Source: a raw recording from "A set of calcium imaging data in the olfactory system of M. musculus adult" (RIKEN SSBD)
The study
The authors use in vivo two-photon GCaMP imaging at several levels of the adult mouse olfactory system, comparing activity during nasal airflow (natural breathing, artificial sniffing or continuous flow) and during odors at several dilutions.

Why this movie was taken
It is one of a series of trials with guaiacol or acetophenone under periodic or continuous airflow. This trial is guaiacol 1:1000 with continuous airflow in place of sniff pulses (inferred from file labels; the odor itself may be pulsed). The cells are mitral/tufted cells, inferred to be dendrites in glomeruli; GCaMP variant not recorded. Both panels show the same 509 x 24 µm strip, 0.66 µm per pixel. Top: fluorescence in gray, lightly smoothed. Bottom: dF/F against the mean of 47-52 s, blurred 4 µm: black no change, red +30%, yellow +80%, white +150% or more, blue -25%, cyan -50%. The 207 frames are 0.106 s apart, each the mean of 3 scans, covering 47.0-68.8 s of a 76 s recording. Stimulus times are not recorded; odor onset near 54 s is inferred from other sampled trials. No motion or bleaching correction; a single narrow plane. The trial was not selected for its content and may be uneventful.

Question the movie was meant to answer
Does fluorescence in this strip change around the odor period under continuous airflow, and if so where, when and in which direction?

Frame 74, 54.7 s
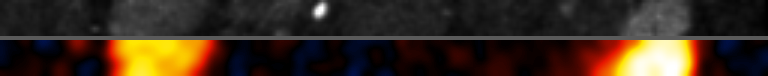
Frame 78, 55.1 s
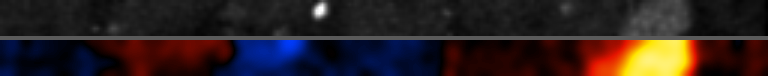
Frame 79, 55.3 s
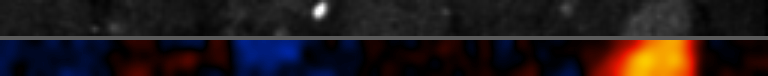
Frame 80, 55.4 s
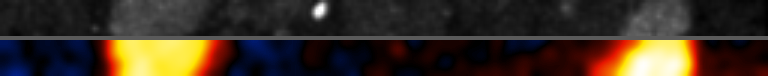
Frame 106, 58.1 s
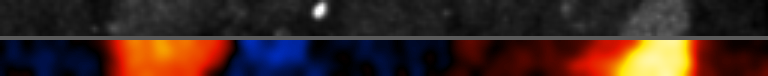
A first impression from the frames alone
The lag of the stronger glomerulus grows during the odor train, and a same-phase frame comparison argues against frame aliasing. Seen: at frame 80 (55.4 s) both glomeruli jump together. At frame 114 (59.0 s) the weaker one jumps to nearly the same level, about +100%, while the stronger one is still fading near +55-60%. Arithmetic: these frames are 34 frames, about 3.60 s, apart. That is almost exactly six 0.60 s beats, so both sample nearly the same point of the cycle. The weaker glomerulus matches across the pair and the stronger one does not, so the lag probably grew. Frame 125 again shows the weaker one rising while the stronger one falls. Inference: the glomerulus that started at least as early slides later in the cycle, so response phase changes with recent history. Receptor adaptation, accumulating presynaptic inhibition or a higher threshold on a shifting baseline could do this. If generally true, a downstream phase code would drift during repeated sampling of one odor.

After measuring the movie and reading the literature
One glomerulus fires later with each odor pulse
In all three trials with one odor in a mouse's olfactory bulb, the more strongly responding of two spots fell about 50 milliseconds further behind the other over ten odor pulses, which fits the known slowing of responses during adaptation, though the cause was not tested.

Mouse olfactory bulb glomeruli respond to each odor pulse with a burst. Here two glomeruli gave ten bursts about 0.6 s apart. The first reader compared frames 80 and 114 and argued that the stronger one had fallen behind. The pixels support this: the weaker has almost the same value in both frames (2.70 and 2.59), while the stronger drops from 3.39 to 1.48.

I timed every burst. Between bursts 2-3 and bursts 8-10 the half-rise lag of the stronger glomerulus grows from 35 to 83 ms here, from 24 to 73 ms in trial 37 and from 6 to 61 ms in trial 39: one pair, 3 of 3 guaiacol trials. Fits that model calcium decay and frame averaging agree. Traces simulated with a constant lag change by -0.7 +/- 7.9 ms, at most 17.7 ms in 150 runs, even on this coarse frame grid, and changing the decay time does not help. Averaging three scans therefore did not create the drift, although it blurs each single burst. The field does not move.

Which glomerulus moves? Against a 0.599 s clock, measured from airflow in trial 39 and assumed in the other two, the stronger rises later by 56, 49 and 33 ms, and the weaker by 8, 0 and -22 ms. Several results limit the claim. The first-burst lag depends on the method, so who starts first is unknown. The stronger burst's end shifts less than its start, so it narrows as well as slides. In trial 39 part of the change is the weaker one moving earlier. Most growth is over by bursts 5-8.

Short-term adaptation is the likeliest cause, about 65%, but no mechanism was tested. Adaptation in awake mice is reported to delay excitatory mitral/tufted spikes by a median 4 ms, sharp ones by 15-24 ms, by the seventh sniff (PMC4672005). A result against a simple version is that both glomeruli weaken from burst 2 to 10, the weaker one proportionally more (9-23% against 7-14%), yet only the stronger is delayed. Changing odor delivery combined with different receptor sensitivities is the main rival; there is no concentration trace.

With acetophenone this pair barely pulses and cannot be tested. Three other glomeruli move later in both trials from burst 3 (6 of 6, 12-91 ms), but their first bursts fit poorly.

The source paper could not be found, so whether it reports this is unknown. What is left as new is the repeatable change in relative timing within one pair, and delay without matching amplitude loss. The landmarks match across trials, so this is probably one field in one animal (inferred).

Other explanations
1. Frame aliasing, frame averaging or decay of the previous burst with a constant lag: rejected by simulations, by rise, peak and fall times, and by 3 of 3 trials. About 2%.
2. Odor delivery or residual odor in the nose changing over the train, with each receptor's sensitivity setting its own delay: not testable, no concentration trace. A simple delay common to both is excluded because the lag between them grows. About 20%.
3. Slow change in indicator behaviour in the brighter glomerulus: static saturation and changing decay time do not reproduce it; a change in rise kinetics is not excluded. About 6%.
4. Mixing with an airflow-driven signal: plausible for L's 22 ms advance in trial 39; no airflow rhythm is seen before odor in 37 and 38. About 6%.
5. Motion or focus: landmark shift at most 0.1 display pixel, core sub-regions agree. About 1%.

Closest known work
PMC4672005 (opened) is nearest. Awake mouse mitral/tufted spikes, first against seventh sniff: adaptation reduced amplitude and delayed excitatory responses by a median 4.1 ms, sharp ones by 15-24 ms, with larger changes for early responses. Same: responses move later over repeated sampling. Differs: spikes, no simultaneously imaged glomerulus pair, no burst-by-burst relative lag, smaller median shifts. Left as new: the course of relative lag in one identified pair, and the weaker glomerulus losing amplitude without delay.
PMC8059884 (opened): glutamate input changes across successive inhalations in a glomerulus-specific way. It describes latency differences between glomeruli as consistent across repeated inhalations in an awake example, which goes against generality here.
PMC4585128 (opened): glomerular habituation after 30 s of odor attributed to the periphery; amplitude, not phase.
PMC6597857 (opened): single inhalations at 0.25 Hz to minimise adaptation. PMC6397952 (opened): cites PMC4672005 for adaptation. PMC6397951, PMC6325545 and PMC3610170 opened: nothing on this effect with the words tried.

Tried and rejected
- Constant-lag nulls, with constant or changing decay: do not reproduce the drift.
- Per-burst width instead of a shared width: lag curve unchanged.
- Saturation and Hill transforms: growth from burst 2 unchanged.
- Burst-1 lag: discarded, depends on the method.
- A 0.605 s period taken from R: makes L seem to run early; replaced by the 0.599 s airflow clock.
- 'Amplitude nearly constant after burst 2': withdrawn, R falls 7-14%.
- A pure shift of R's burst: narrowed, since its falling edge moves less than its rising edge in 3 of 3 trials.
- Edge of R (x 580-610): inconsistent shifts of -25, +71 and -2 ms, not used.
- Acetophenone bursts 1-2: fit poorly, so those trials are support only.
- Not run: unaveraged 35 ms scans, glutamate sensor, receptor block; none available.

